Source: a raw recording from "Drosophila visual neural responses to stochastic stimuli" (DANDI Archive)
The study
The authors alter individual cell types of the fruit fly motion-detection circuit, by ion channel expression or synaptic block, and ask how the timing of their signals relates to speed tuning. T4 (light edges) and T5 (dark edges) are direction-selective; Mi4 is one of T4's inhibitory inputs.

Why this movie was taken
It is one recording of a collection made to compare T4/T5 responses across manipulations. Here, in a living female fly, tetanus toxin blocks synaptic output of Mi4 (T4T5_GC6f_Mi4_TNT). T4 and T5 in the optic lobe express GCaMP6f (brighter when calcium rises), imaged by two-photon at 930 nm. Left: fluorescence, fixed contrast. Right: dF/F against each pixel's 25th percentile, from -40.4% (black) to +237.6% (white). The clip covers 0-59.69 s (195 frames, about 0.31 s apart, each averaging 4 raw frames), only the first 780 of 12762 raw frames; times assume 13 Hz (one header says 3 Hz). Visual stimuli were used in the session, but their content and timing here are not stored. Scale unknown. Frames appear already motion-corrected, so black margins and jumps may occur; stripes or uniform flicker are probably stray stimulus light. Not chosen for its content; may be uneventful.

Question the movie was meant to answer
With Mi4 output blocked, does T4/T5 calcium change during the session, and if so where and when?

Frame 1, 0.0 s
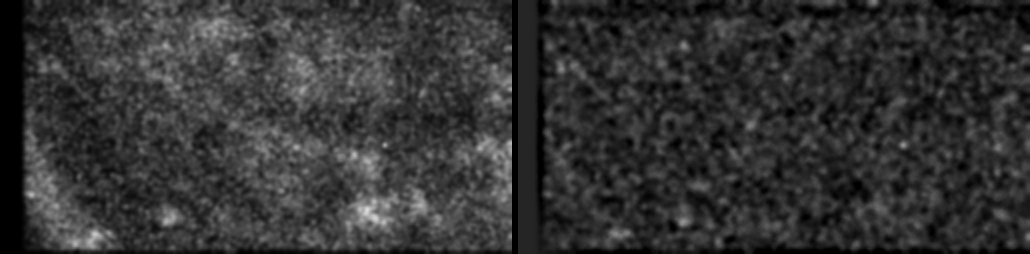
T4 and T5 neurons compute the direction of local motion in the fly's optic lobe. T4 dendrites in the medulla compare light-edge signals from neighbouring points in space, T5 dendrites in the lobula do the same for dark edges, and both send axons to four direction-specific layers of the lobula plate. In T4, fast excitation from Mi1 and Tm3 is shaped by slower, spatially offset inputs. One is Mi4, a GABAergic cell known from other work to inhibit one side of the dendrite. Here tetanus toxin cleaves synaptobrevin in Mi4, so its vesicle release should be blocked while the cell itself survives. T4 should lose one inhibitory arm, whereas T5, which lacks major direct Mi4 input, should be less affected. GCaMP6f reports the resulting calcium in both types together.

At the start, the T4/T5 population looks close to rest. Resting GCaMP6f fluorescence outlines diffuse neuropil, with broad bands and brighter clumps that are probably bundled terminals or dendrites, though the layers cannot be assigned here. The dF/F map is mostly fine grain, with only a few faint specks above it and no coherent group of active processes. Losing Mi4 inhibition has therefore not left these cells in obvious widespread calcium elevation, although a steady rise would be hidden in the baseline.

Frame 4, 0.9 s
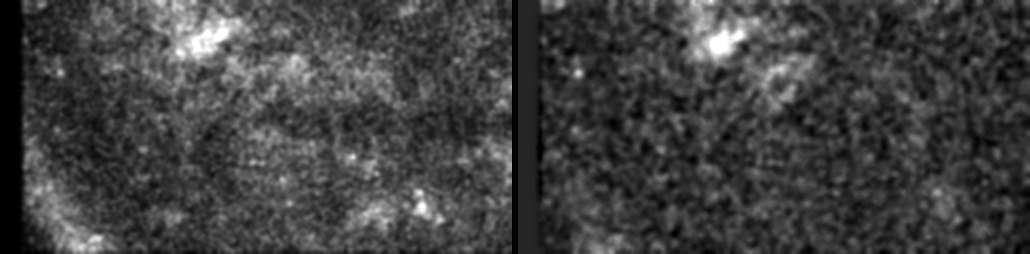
A small group of T4/T5 processes has now become active while most of the population stays near rest. Calcium begins to rise faintly and diffusely in one patch of neuropil by 0.3 s, is clear by 0.6 s, then climbs steeply into a compact core by 0.9 s, where dF/F reaches the top of its range. A neighbouring patch follows more weakly from 0.6 s, still rising at 0.9 s.

Depolarisation probably opens voltage-gated calcium channels in neighbouring terminals or dendrites that view adjacent points in space. Because the optic lobe is retinotopic, this sequence could reflect an edge crossing the visual field, but two patches and an unknown stimulus cannot establish that. A third, distant clump also brightens weakly, is strongest at 0.6 s and is already fading at 0.9 s, so more than one site may be driven at once. Tissue movement is less likely for the main core, since it brightens in place over successive frames while the resting anatomy holds its position.

So T4/T5 can still respond locally and strongly with Mi4 output blocked. Whether the response is larger or slower than normal needs control flies.

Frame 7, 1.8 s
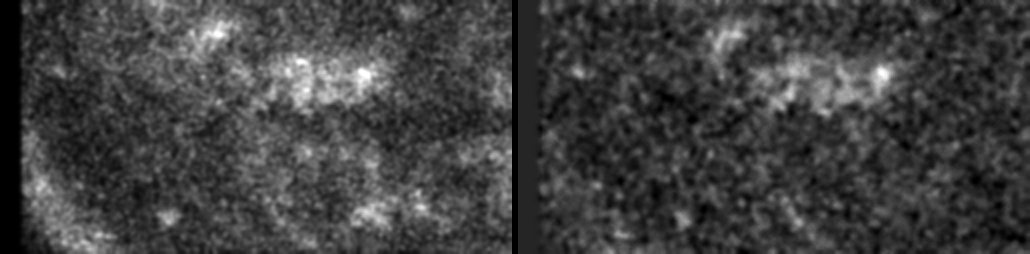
T4/T5 activity is now being handed along a row of neighbouring processes. The first group is recovering: its core dims only slightly by 1.2 s and fades clearly through 1.5 and 1.8 s, as calcium is pumped out or buffered and GCaMP6f releases it. Meanwhile the second patch stays active, and processes farther along the same band join in. A compact spot at the far end, faint at 1.2 s, is distinct by 1.5 s, and the stretch between fills in by 1.8 s. Most other neuropil stays near baseline.

With a third group recruited on the same side, the sequence fits a retinotopic sweep better than before, probably an edge crossing successive receptive fields. The order is not strict, since the far spot brightens before the stretch leading to it, so flicker or staggered responses remain possible. The first group's decline shows that its calcium can fall within about a second without Mi4 output, though whether that is slowed cannot be judged here.

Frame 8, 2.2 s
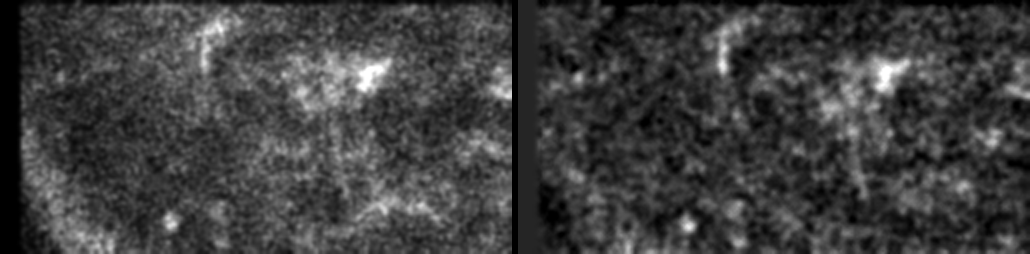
T4/T5 activity is now concentrated at the far end of the active band. The compact spot there grows into a larger, saturated cluster of processes, while calcium falls in the part of the band nearest the earlier groups and only a patchy middle stretch stays raised. The peak has thus moved on along the row again, which fits probable sequential drive of retinotopic neighbours, with earlier processes recovering as later ones respond.

Two thin neurites also appear, one at the first group and a fainter one leaving the band at a steep angle. They could be T4/T5 axons or fine branches filling with calcium. However, resting structures elsewhere changed shape in the same step, a clump giving way to a thin arc, so the brain probably shifted slightly in depth and brought other processes into focus. That makes the neurites weak evidence of activity, and may exaggerate the far cluster's growth, although its rise began before the shift.

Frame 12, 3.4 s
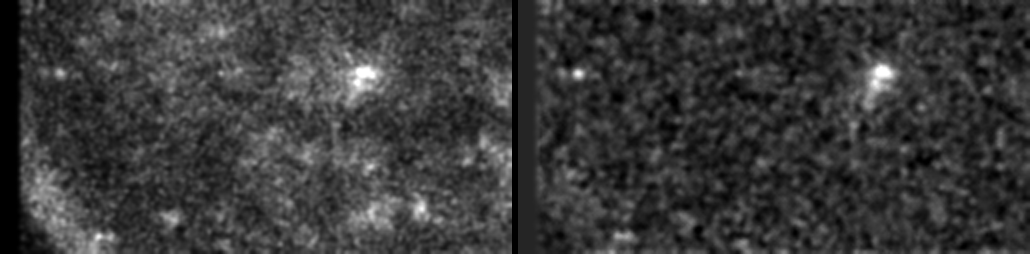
T4/T5 activity has narrowed to the far cluster, which holds its calcium while its neighbours recover. The middle stretch of the band is still weakly raised at 2.8 s and near baseline by 3.4 s, but the cluster keeps a bright core throughout. No further group takes over next to it, so the apparent sweep has stalled or ended here. Continued synaptic drive probably sustains the core, though slow calcium clearance and GCaMP6f decay could prolong it. It has outlasted the first group's peak, but without stimulus timing or controls that cannot be attributed to Mi4 block.

The neurite at the first group and many scattered specks disappear as the tissue resettles at 2.8 s, supporting a focus change for those. A thin, broken process trailing from the cluster is visible at 3.1 and 3.4 s, after resettling, so it is more probably a calcium-filled T4/T5 branch. A tiny isolated spot at the opposite side also brightens by 3.4 s, perhaps a single varicosity.

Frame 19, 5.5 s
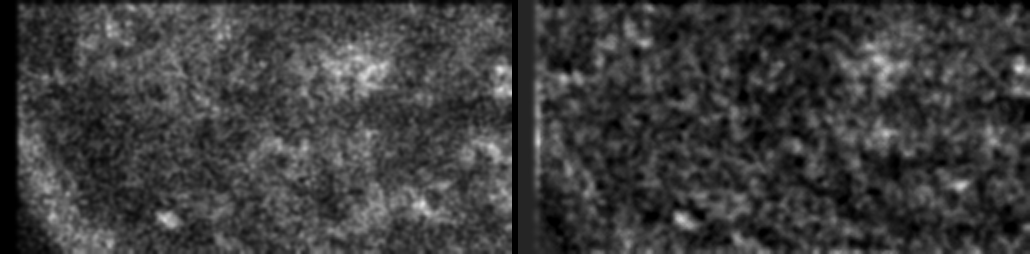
The far T4/T5 cluster now recovers, ending the first bout of activity. Its core stays saturated to about 4.0 s, with side branches and a beaded trailing neurite visible at 3.7 s, probably calcium-filled arbor of one or a few cells. It then falls steeply by 4.3 s and is near baseline by 4.9-5.2 s. Excitatory drive probably stopped, letting extrusion and buffering clear the calcium. Thus even the longest response, about 2.5 s, shuts off within roughly a second without Mi4 release; whether that is slower than normal is unknown.

The diffuse rise at 5.5 s is weak evidence of new activity. It comes with brightening of scattered clumps, several of which also brightened at 4.0 s, suggesting the brain moved to a similar depth both times. The cluster is much dimmer than at 4.0 s, which supports real recovery. The isolated spot noted earlier comes and goes between frames, so focus may explain it better than calcium.

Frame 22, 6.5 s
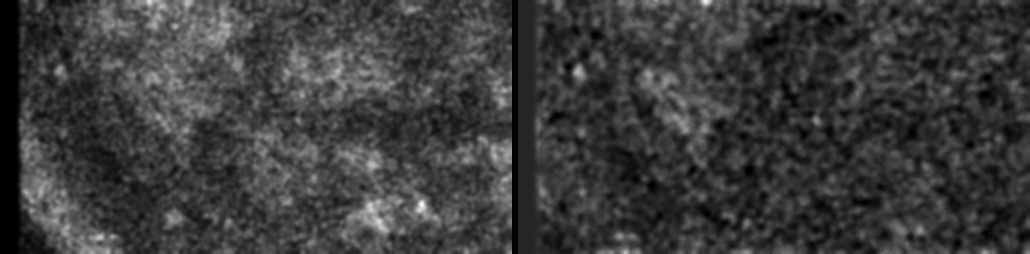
Most of the T4/T5 population is back near rest after the first bout. The diffuse rise seen at 5.5 s fades gradually through 5.8 and 6.2 s and is gone by 6.5 s. It fades as the displaced tissue returns to its usual plane, which fits a drift in depth better than calcium clearance, although a small synaptic response decaying cannot be excluded.

By 6.5 s an oblique strip of neuropil, on the side away from the diffuse rise, stands modestly above baseline, after a fainter trace at 6.2 s. The resting anatomy has by then settled back into its usual arrangement, in which this strip is normally not raised. A weak onset of T4/T5 activity is therefore the better reading, with excitatory drive probably reaching a few neighbouring processes, although it would need to develop in place to be convincing.

The quiet elsewhere suggests that losing Mi4 release does not by itself keep these cells firing between responses, though a raised steady level would still be hidden.

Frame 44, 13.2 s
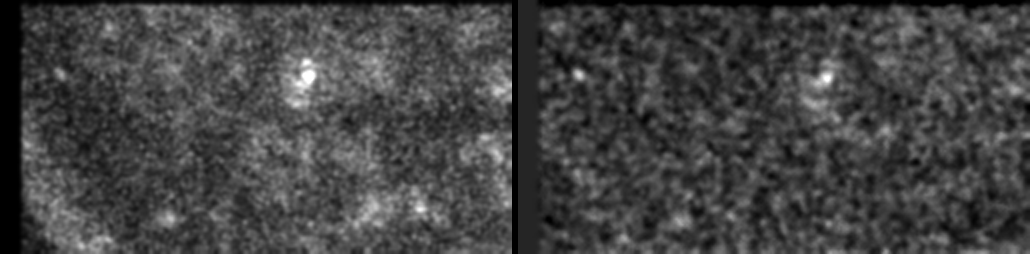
The oblique strip gives a modest, brief T4/T5 response, then most of the population rests for several seconds until one compact cluster fires. The strip gains a small bright core and peaks at 6.8 s, fades through 7.1 and 7.4 s and is close to baseline by 8.3 s. The resting anatomy holds still at the peak, so a small calcium rise in a few processes is more likely than a focus change. The scattered specks and arcs at 7.7 s, and the weaker patches at 11.1 s, are different: the whole resting anatomy is displaced then, in the same way as at 2.2, 4.0 and 5.5 s, so the brain probably moves repeatedly between the same two positions. The map is nearly flat at 8.6 and 9.8 s.

The cluster barely differs from rest at 11.7 s, is faintly raised at 12.0 s, strong by 12.3 s and saturated in its core by 12.6 s. It sits on a faint resting clump within the band that was active at 1-2 s. Its dimming at 12.9-13.2 s comes with another shift of the tissue and return of the isolated spot, so it may be partly loss of focus rather than calcium falling. Excitatory drive has probably depolarised a few neighbouring terminals or dendrites. The long quiet again gives no sign of widespread firing without Mi4 output.

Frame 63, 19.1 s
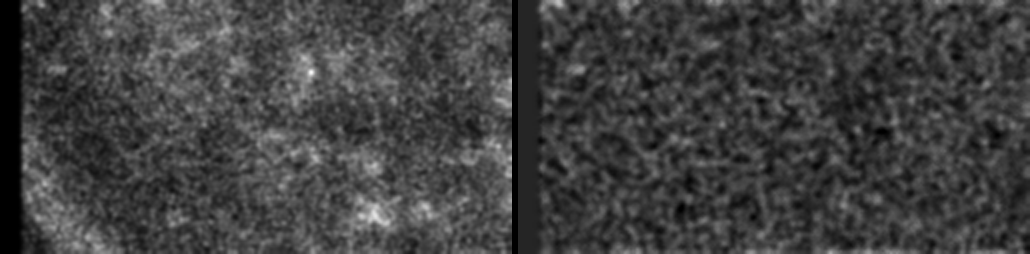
A small set of T4/T5 processes gives a convincing local calcium response at least twice, while the rest of the population stays near rest. The cluster that fired from 12.3 s is again saturated at 13.5-14.2 s, with a smaller active clump beside it, then falls in steps to near baseline by 15.1-15.4 s. The same core climbs again at 15.7-16.0 s and is bright at 17.2-17.8 s, somewhat weaker than the first time, before falling sharply at 18.2 s and reaching rest by 19.1 s. The resting anatomy stays in its usual arrangement during the decline at 14.5-15.4 s, so that fall is calcium rather than lost focus. The dip at 16.6 s is less certain because the tissue shifts in the same frame.

Excitatory input probably returned to the same few cells, perhaps as successive edges crossed their receptive fields; no sequence along neighbours appears this time. Recovery between responses shows that these processes can reset within about a second without Mi4 release. The isolated spot brightens at 18.2-18.8 s, when the cluster is fading. It tends to brighten when the tissue shifts, so it is probably a resting structure entering focus.

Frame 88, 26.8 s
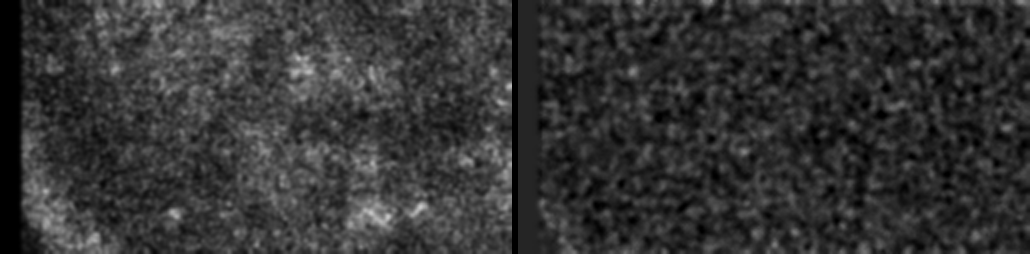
The same compact group of T4/T5 processes fires twice more, while most of the population stays near rest. It lies where the 12-18 s cluster was. Calcium is close to baseline at 21.8 s, rises from 22.2 s, and two adjoining lobes, probably neighbouring terminals or dendritic branches, are bright from 22.5 to 23.4 s. They drop by more than half to 24.0 s, rise again at 24.3 s, stay bright to 25.5 s, and fall to baseline by 26.5 s. The resting anatomy stays put through the dip at 24.0 s, so these are two responses with partial recovery between them rather than one sustained response. Each lasts little more than a second, and the partial recovery takes about half a second without Mi4 release.

A separate group well away from it, faintly raised at 20.9-21.5 s, is active from 22.2 to 23.7 s and back near rest by 24.3 s. It joins the first response but not the second. Shared visual drive could reach two retinotopic sites the first time, with a different stimulus position or direction the second, though the stimulus is unknown.

The length of these responses cannot be attributed to Mi4 block.

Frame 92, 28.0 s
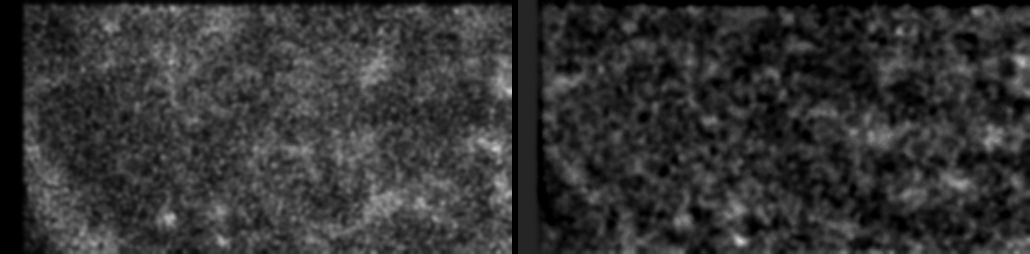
The T4/T5 population stays near rest, and what changes at the end is most likely the position of the brain rather than calcium. From 26.8 to 27.7 s the dF/F map is almost flat, including at the group that has just recovered, so its processes do not rebound or fire again in the second after their response.

At 28.0 s many neuropil patches rise moderately within one frame while others fall below baseline. The resting anatomy is rearranged in the same step: the faint clump of the recovered group drops out of view, another appears farther along the same band, and a pair of bright clumps elsewhere merges into an elongated strip. The correction margin shifts too. The tissue takes on the same displaced arrangement as at 2.2, 4.0 and 5.5 s. Paired gains and losses fit labelled processes moving into and out of the imaging plane, perhaps because the fly moved.

A weak T4/T5 response within the raised patches cannot be excluded, but it would have to persist or grow in place once the tissue settles.

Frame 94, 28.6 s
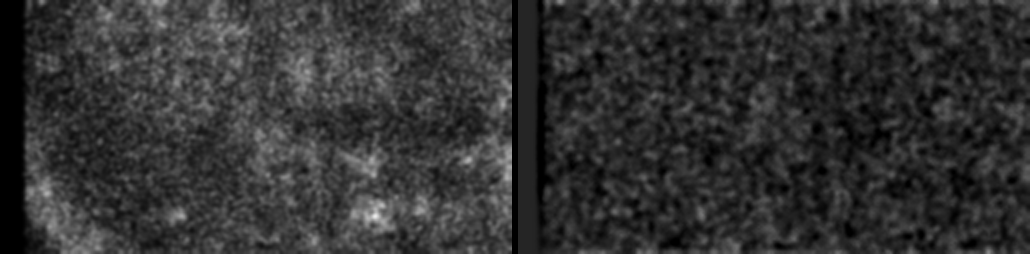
The T4/T5 population is at rest, and the scattered rises at 28.0 s now look like displaced tissue rather than calcium. By 28.3 s nearly all the raised patches have returned to baseline together, in a single frame, and the neuropil that had fallen below baseline recovers in the same step. Earlier responses here took several frames, up to about a second, to decay, and GCaMP6f itself would probably leave some residual signal after 0.3 s. The resting anatomy returns too: the elongated strip separates into its two clumps again, and the recovered group's own clump reappears, faint and without raised dF/F, so those processes have not fired again. Nothing persists or grows in place, which was the test for a hidden response.

Two tiny spots at 28.3 s are gone by 28.6 s, too brief to count as activity. Whatever moved the brain, probably the fly itself, left no lasting T4/T5 calcium response that can be seen.

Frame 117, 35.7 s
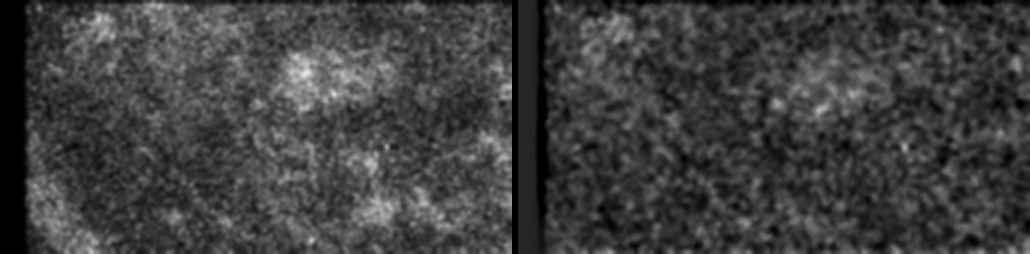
A small, elongated T4/T5 process or group of processes responds between 30.8 and 32.3 s, well away from the compact cluster that fired up to 25.5 s but close to the separate group active at 22-24 s. Its calcium is at rest at 29.8 s, faint at 30.8 s, climbs through 31.1 and 31.4 s to a peak at 31.7 s, and falls through 32.0 and 32.3 s to near baseline by 32.9 s. This graded rise and fall in one place favours calcium over focus.

A thin oblique neurite below it follows almost the same course. It begins as a spot at 31.1 s, lengthens to a clear process by 31.7-32.0 s and fades at 32.3 s. It is also visible in raw fluorescence, and the tissue does not take the displaced arrangement of earlier shifts. It is therefore probably a calcium-filled T4/T5 neurite, perhaps of the same responding cells, although no continuous link is visible and the anatomy matches its usual plane slightly less well in these frames.

At 35.4-35.7 s a broad patch of neuropil rises moderately around an existing clump, and the separate group from 22-24 s brightens weakly in a rounder shape. Visual drive could be recruiting many neighbouring processes, but movement remains possible until this patch grows or decays in place.

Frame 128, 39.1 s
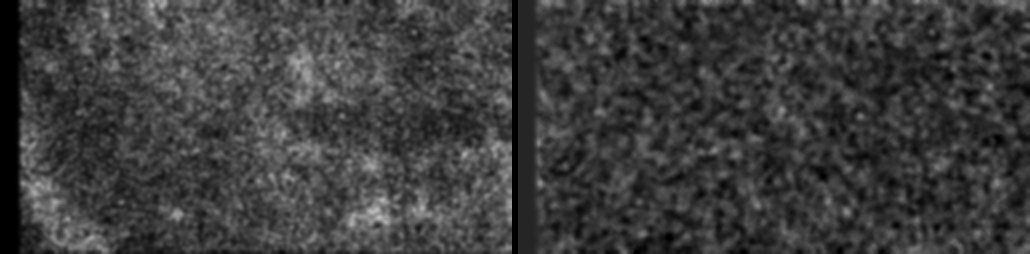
The elongated T4/T5 process that responded at 31-32 s responds again, while the broad rise at 35.7 s stays modest. Its calcium climbs from 36.6 s, shows a compact spot at 36.9 s, fills the same elongated outline at its peak at 37.2 s and is down by half at 37.5 s. The resting anatomy is not displaced at 36.9-37.2 s, so excitatory drive has probably returned to the same cell or few cells. The end of the response is less certain, because the tissue shifts at 37.5-37.8 s and may hasten the apparent fall.

Around the existing clump of the broad patch, calcium signal stays weakly raised to 37.5 s, but its brightest part changes place and outline between frames rather than growing in one spot. At 37.8 s it breaks into a ring beside pockets below baseline, and by 38.5 s the map is nearly flat. Weak drive to many neighbouring processes is possible, with movement shaping its last frames. A smaller spot seen from 37.5 to 38.5 s is the isolated spot that tends to brighten when the tissue shifts.

The flat map at 39.1 s again shows no widespread firing without Mi4 output.

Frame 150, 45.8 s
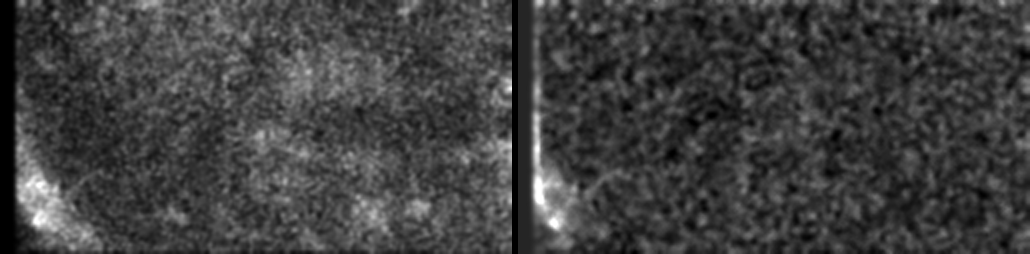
A group of T4/T5 processes in the curved band at the border of the imaged neuropil probably begins to respond, while the rest of the population stays near rest. The band is already visible at rest. Its raised signal is faint at 43.7 s, stronger along its outer side at 44.6 s, and by 45.8 s includes two bright cores. The fluorescence brightens too, while most other clumps roughly hold position, so excitatory drive may be reaching neighbouring terminals or dendrites there.

The straight bright rim running along the border from 40.3 s is not calcium: motion correction shifts that edge, giving it an artificially low baseline. This also makes dF/F in the outer core unreliable, but the rise reaching inward is harder to explain that way.

A thin neurite extending inward at 45.8 s may be a calcium-filled branch of a responding cell, or a process brought into focus. Decay in place would strengthen the case for a response.

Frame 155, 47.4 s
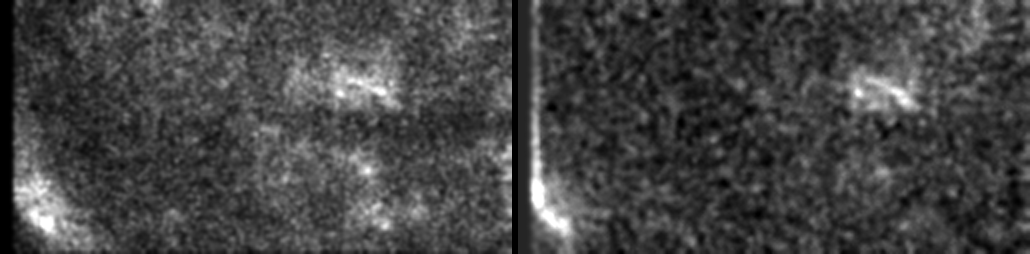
T4/T5 processes respond in the interior neuropil, largely at the end of the band that held the longest response of the first bout. A faint rise in the same patch at 46.2-46.5 s weakens by 46.8 s. The signal returns diffusely at 47.1 s, and by 47.4 s a slender oblique process and a compact spot beside it stand out, brighter in raw fluorescence too. Excitatory drive is probably filling one neurite and a neighbouring terminal with calcium. The sharp outline appears in one step, so a small depth change may contribute, but quiet neuropil elsewhere neither sharpens nor takes the displaced form of earlier shifts.

The border band does not show the decay I was looking for: its signal keeps climbing, and by 46.8-47.1 s its inner part has roughly doubled over its resting level. Its cores blur at 46.2 s and one re-forms at 47.4 s. Sustained or growing activity and slow drift both fit. The thin neurite seen there at 45.8 s is gone by 46.2 s, too fast for much confidence in a calcium signal.

A compact spot at the opposite edge of the imaged neuropil is also bright at 46.2-46.5 s and mostly gone by 46.8 s. It may be a brief response in processes cut off by the edge of view, but its position makes it weak evidence.

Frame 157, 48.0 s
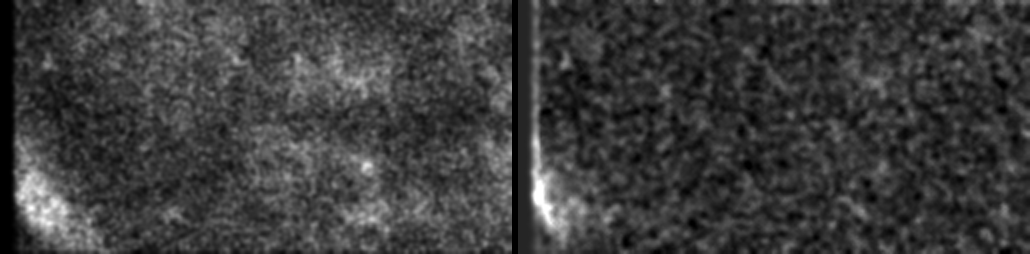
The interior T4/T5 group returns almost to rest within about 0.6 s, which favours a brief calcium response over a pure focus change. At 47.7 s its signal is slightly weaker but still raised in the same patch, with the compact spot in place; by 48.0 s only a faint trace remains. Excitatory drive probably stopped, and this graded fall is plausible for calcium clearance plus GCaMP6f decay.

The slender process loses its sharp outline in one step, as the core in the border band and the clump below blur, so a small depth change there cannot be excluded. Quiet neuropil elsewhere does not blur with them, and that clump's compact spot is distinct again at 48.0 s while the interior group stays dim, which supports real recovery. It shows again that a response can end quickly without Mi4 release.

The border band stays bright and broad without clear decay, so sustained activity and slow drift remain unresolved.

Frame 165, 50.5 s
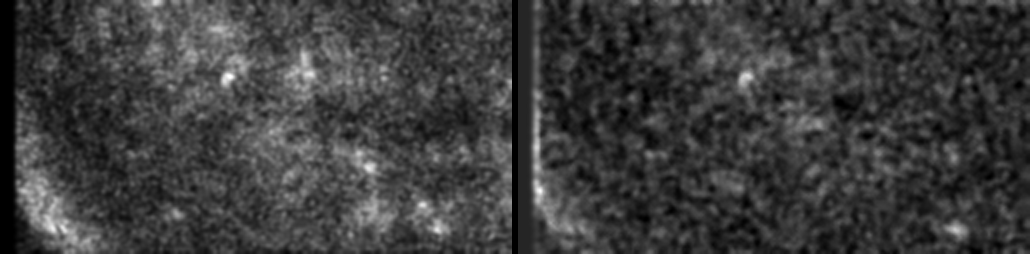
Two neighbouring sets of T4/T5 processes give brief, modest calcium responses in turn. At 48.6 s part of the group active at 47.4 s brightens again for one frame as a thin oblique strand. A patch beside it is near rest to 48.9 s, faintly raised at 49.2 s, and strongest at 49.5 s, when a branched set of processes brightens in raw fluorescence too. By 50.2 s one part is still raised, and by 50.5 s only a diffuse trace. Brief excitatory drive followed by calcium clearance fits this graded rise and fall, although its outline changes and the neighbouring dark zone shifts, so drift may contribute.

At 50.5 s two compact spots appear far apart, probably single terminals or varicosities. The brighter one stands over a weak rise already present at 49.8 s, which favours calcium, and the tissue is not in the displaced arrangement of earlier shifts. Some clumps sharpen and the border band narrows in the same step, so a small focus change cannot be ruled out.

The border band's signal weakens gradually from 48.3 s, especially on its inner side. That is the decay I was looking for, but over seconds it still fits slow drift as well as fading activity.

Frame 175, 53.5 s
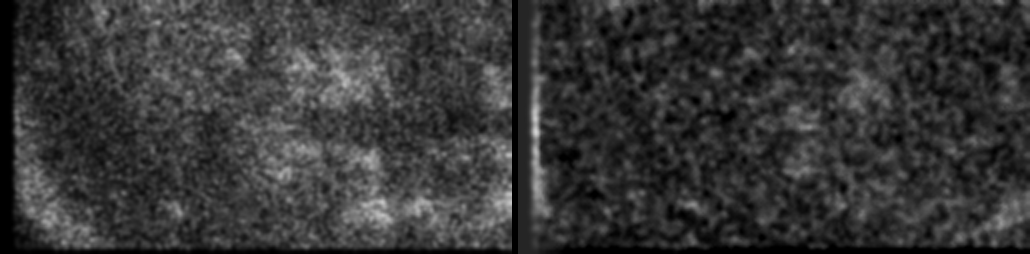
Several small T4/T5 sites give brief, weak responses as the population settles back towards rest. Of the two compact spots at 50.5 s, one is still bright at 50.8 s and gone by 51.1 s. The other, near the far lower corner, strengthens to 51.1 s in a broader shape and is near baseline at 51.4 s, probably a brief calcium rise in a few terminals. An existing clump with thin processes in the interior rises over the same frames to a clear peak at 51.1 s and drops at 51.4 s, then stays unevenly raised until about 53.2 s. The graded rise, with the tissue outside its earlier displaced arrangement, favours calcium, although some outlines also sharpen at 50.5-51.1 s and a small depth change may add to it.

The border band keeps fading, and by 53.5 s its inward part is almost at baseline, leaving mainly the artificial rim. This fall takes about five seconds from 48.3 s, whereas clearer responses here ended within about a second. Drift, or slowly waning drive, therefore fits better than simple calcium clearance after input stops.

Faint interior patches at 52.9-53.5 s and a weak rise at the far corner at 53.2-53.5 s are too slight to count as activity yet.

